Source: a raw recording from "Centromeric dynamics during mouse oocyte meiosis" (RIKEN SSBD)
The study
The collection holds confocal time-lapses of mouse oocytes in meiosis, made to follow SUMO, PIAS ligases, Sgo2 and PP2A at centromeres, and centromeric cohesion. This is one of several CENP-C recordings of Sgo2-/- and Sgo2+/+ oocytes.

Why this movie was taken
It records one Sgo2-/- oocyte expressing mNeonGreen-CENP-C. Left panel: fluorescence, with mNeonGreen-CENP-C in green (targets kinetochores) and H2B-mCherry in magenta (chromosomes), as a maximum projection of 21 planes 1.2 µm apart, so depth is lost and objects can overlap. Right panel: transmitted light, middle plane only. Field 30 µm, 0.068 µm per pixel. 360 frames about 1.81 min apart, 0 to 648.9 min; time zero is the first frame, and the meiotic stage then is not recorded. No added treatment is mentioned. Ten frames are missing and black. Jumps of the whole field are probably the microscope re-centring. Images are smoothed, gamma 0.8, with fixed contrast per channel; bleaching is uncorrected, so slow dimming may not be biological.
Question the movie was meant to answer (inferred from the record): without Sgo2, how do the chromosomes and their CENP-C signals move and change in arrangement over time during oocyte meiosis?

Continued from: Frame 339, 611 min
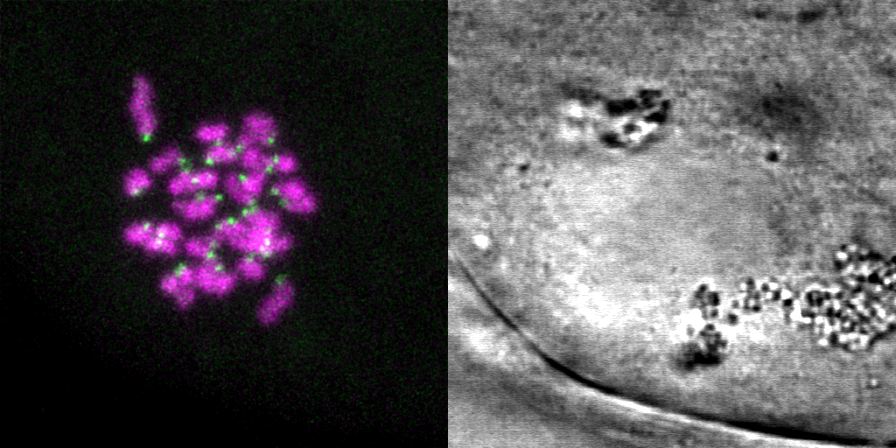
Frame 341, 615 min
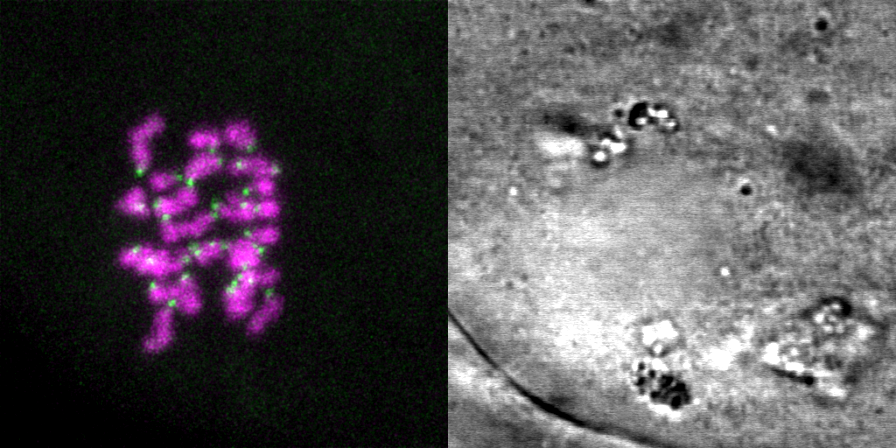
The oocyte's retained chromosomes reshape within about 4 min without resolving into a metaphase II plate. The set narrows from about 13 to 11 µm on one axis and, counting its projecting arms, still reaches about 16 µm on the other, while many rods line up side by side in loose rows. Such rapid, collective change fits a spindle tipping or rolling toward a more side-on view, with rods aligned along microtubules; partial congression could contribute.

The persistent peripheral rod draws in by roughly 1 µm and its arm kinks midway, yet its single CENP-C focus stays at the inner end. Another rod, about 3.4 µm long, swings out from the opposite side by 613 min in the same orientation. Both fit chromatids held at the kinetochore with flexible, free arms, and neither shows split sisters. The last rod's earlier outward move was therefore not lasting ejection, and rearrangement remains the rule without Sgo2. Foci about 0.6 µm apart near the middle could still mark a dyad or neighbours.

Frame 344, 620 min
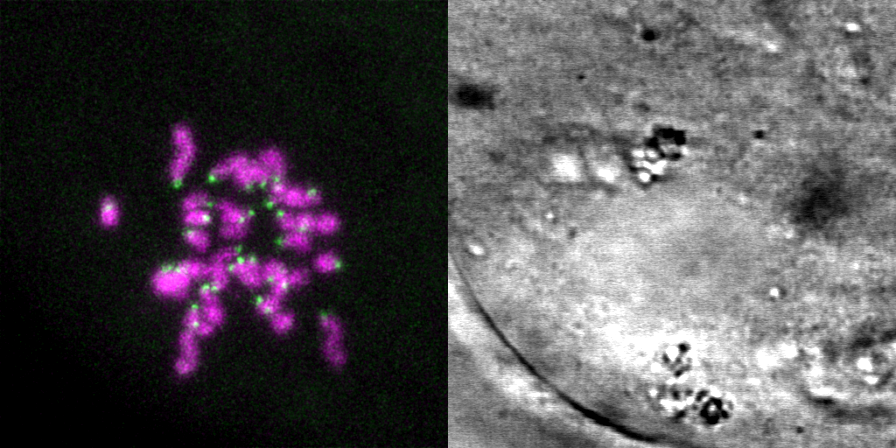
The oocyte's retained chromosomes loosen again instead of congressing. The main set widens from about 11 to nearly 13 µm, and by 620 min the side-by-side rows give way to a ragged ring of rods around sparse gaps. The rows at 615 min were therefore transient, which argues against the partial congression I allowed; spindle tipping or rolling could account for much of the collective change.

One small body behaves independently: it detaches by 616 min and moves about 3-4 µm away from its neighbours in 5 min, close to 0.7 µm/min. Its single CENP-C focus lies off-centre but on no constant side, and its compact shape suggests a rod seen nearly end-on. Poleward pull on a monooriented chromatid, arm ejection and tilting of the group therefore cannot be told apart.

A rod on the opposite flank also separates by roughly 2 µm, but with CENP-C inward, and the long kinked rod straightens around its inner focus. None shows split sisters, consistent with lost centromeric cohesion without Sgo2; close foci in the main set remain ambiguous.

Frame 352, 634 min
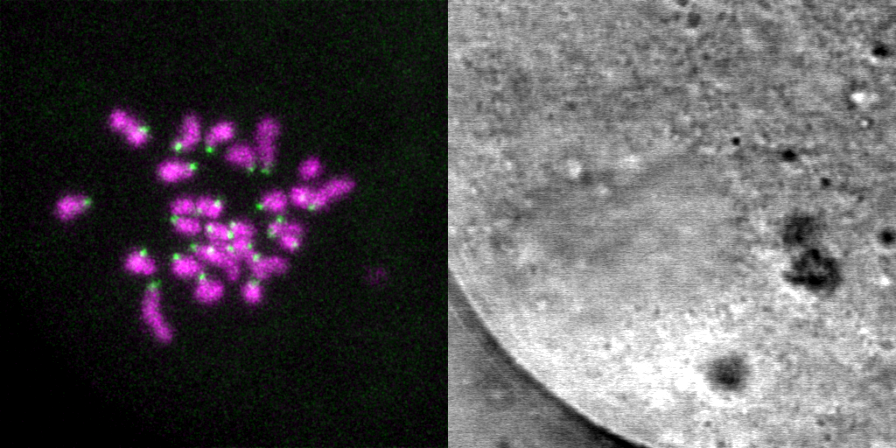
The oocyte's retained chromosomes disperse further rather than congressing, and the looser set shows more individual bodies. Rods part along one flank, widening the main set from about 12 to 16 µm. A central gap opens most clearly by 629 min, then bodies occupy it by 633-634 min. Spindle tipping could rearrange the whole projection this quickly, but chromatids without opposing sister tension would also drift like this.

Several newly isolated rods carry one resolved CENP-C focus at the inward end, arms outward, and roughly 30 bodies remain countable. This strengthens the case for sister separation without Sgo2, while close foci in the crowded part could still hide dyads.

The small detached body now keeps its CENP-C toward the set from 622 min and stays about 5-6 µm from its neighbours, so sustained poleward pull is unlikely; tethering at its kinetochore, with a pivoting arm, fits better. A rod on the opposite flank fades, returns, then nearly vanishes, so some chromosomes probably lie at the edge of the imaged depth and the count may be low.

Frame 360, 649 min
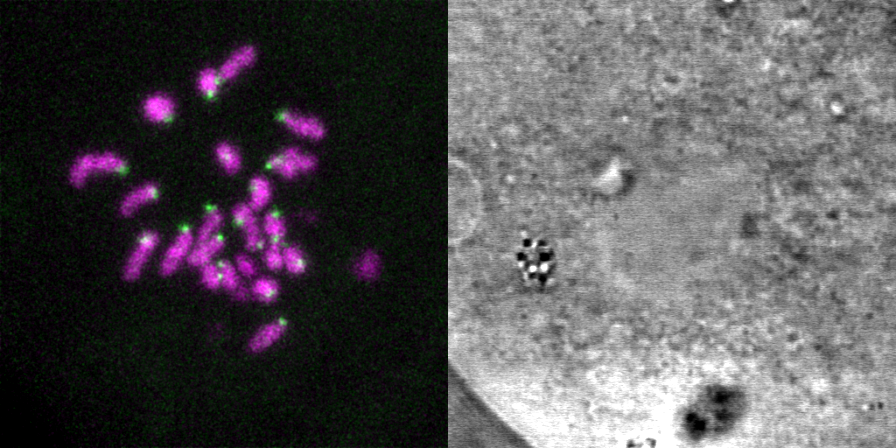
The oocyte's retained chromosomes end the recording widely dispersed, with no metaphase II plate and no anaphase II. They spread further until about 643 min and then hold that extent, about 20 µm, so dispersal levels off rather than continuing. At least ten bodies now stand apart from a crowded group about 8-9 µm across. Many peripheral rods lie beyond the rounded organelle-poor zone, although that zone is seen in one plane only.

Most isolated rods whose CENP-C is resolved have a single focus facing inward, while the arm trails outward, though a few point otherwise; several neighbours become parallel by 647-649 min. Kinetochore microtubules probably hold these chromatids from one side, with no sister to balance the pull, and spindle rotation may turn them together. Two distant rods blur at 643 min and sharpen by 647 min, so the imaged depth still limits the count of about 25.

That excess over 20 dyads, with persistent single foci, strongly favours widespread sister separation without Sgo2, and the slender, staggered rods of anaphase I suggest it began there. The moment at which any one pair parted was not resolved, crowded foci may hide dyads, and a wild-type oocyte at this stage is needed for comparison.

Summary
In meiosis I, kinetochore microtubules pull joined homologs toward opposite poles, while arm cohesion and chiasmata resist. The oocyte begins with intact bivalents, CENP-C at their opposite ends (0 min). It keeps them joined for over 400 min while the spindle turns and tips, and a side-on view shows a well-aligned plate with CENP-C on both faces (407 min). Arm cohesion gives way between 441 and 445 min, fitting separase activation. CENP-C fronts first part at about 2.5 µm/min, then about 1 µm/min, with one pair lagging, and a polar body rounds up from 448-450 min.

Sgo2 normally recruits PP2A, keeping centromeric Rec8 resistant to separase so that sisters stay paired until anaphase II. Here each anaphase set opens into slender, staggered rods, many with one leading CENP-C focus (448-465 min). The retained set is out of view from about 468 min, with probable members reappearing from 559 min. It is clearly visible by 586 min as scattered short rods, most isolated ones carrying one terminal focus. They rearrange, then disperse to about 20 µm by 643-649 min, with no metaphase II plate or anaphase II.

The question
The movie answers in large part. Without Sgo2, bivalents stay joined, biorient and align (0, 407 min), and homologs separate (445-465 min), so these steps are possible without Sgo2 in this oocyte. They may still be impaired: other work reports slower biorientation, stretched bivalents and delayed checkpoint silencing (PMC3816256), and three other Sgo2-/- oocytes of this data set stay in meiosis I for over 700 min. Sister separation probably starts in anaphase I, where one set shows about 35 resolved CENP-C foci, against 20-28 in a Sgo2+/+ set whose foci often pair on broad, two-armed dyads. Afterwards the retained chromosomes never form a plate (586-649 min), and 25-30 countable bodies with persistent single foci exceed 20 dyads. Single chromatids are also what spreads of Sgo2-deficient oocytes show (PMC3816256). No individual pair was followed as it parted, overlap keeps the count short of 40 chromatids, and some dyads may survive. The wild-type recording ends soon after anaphase I, so the later scatter has no control here.

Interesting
1. Late chromatids mostly point CENP-C inward and arms outward (609, 649 min). One-sided kinetochore attachment plus arm ejection could produce this, perhaps on a poorly bipolar spindle. The orientation is a clear majority; the mechanism is a guess. Image tubulin and MTOCs live, then inhibit the chromokinesin Kid.

2. One homolog pair parts late and its kinetochores separate at about half the bulk rate, yet the polar-body member is drawn in by 479 min. A Sgo2+/+ oocyte of this data set also has a laggard, so lagging is not specific to Sgo2 loss. The difference is form: the wild-type laggard has two paired arms, whereas this one is a single slender rod with a second rod's focus about 3 µm ahead (459-466 min). I am confident of the lag, less so that these rods are separated sisters. Label sister centromeres and follow them through anaphase I.

3. Diffuse CENP-C-channel patches flank the chromosomes and turn with the spindle axis (0-407 min). Similar faint patches occur with Sgo2 present, so they are not a mutant feature. They could be MTOC-associated CENP-C or nonspecific signal. Polar position is likely, identity uncertain. Co-stain pericentrin, and compare mNeonGreen alone and endogenous CENP-C.

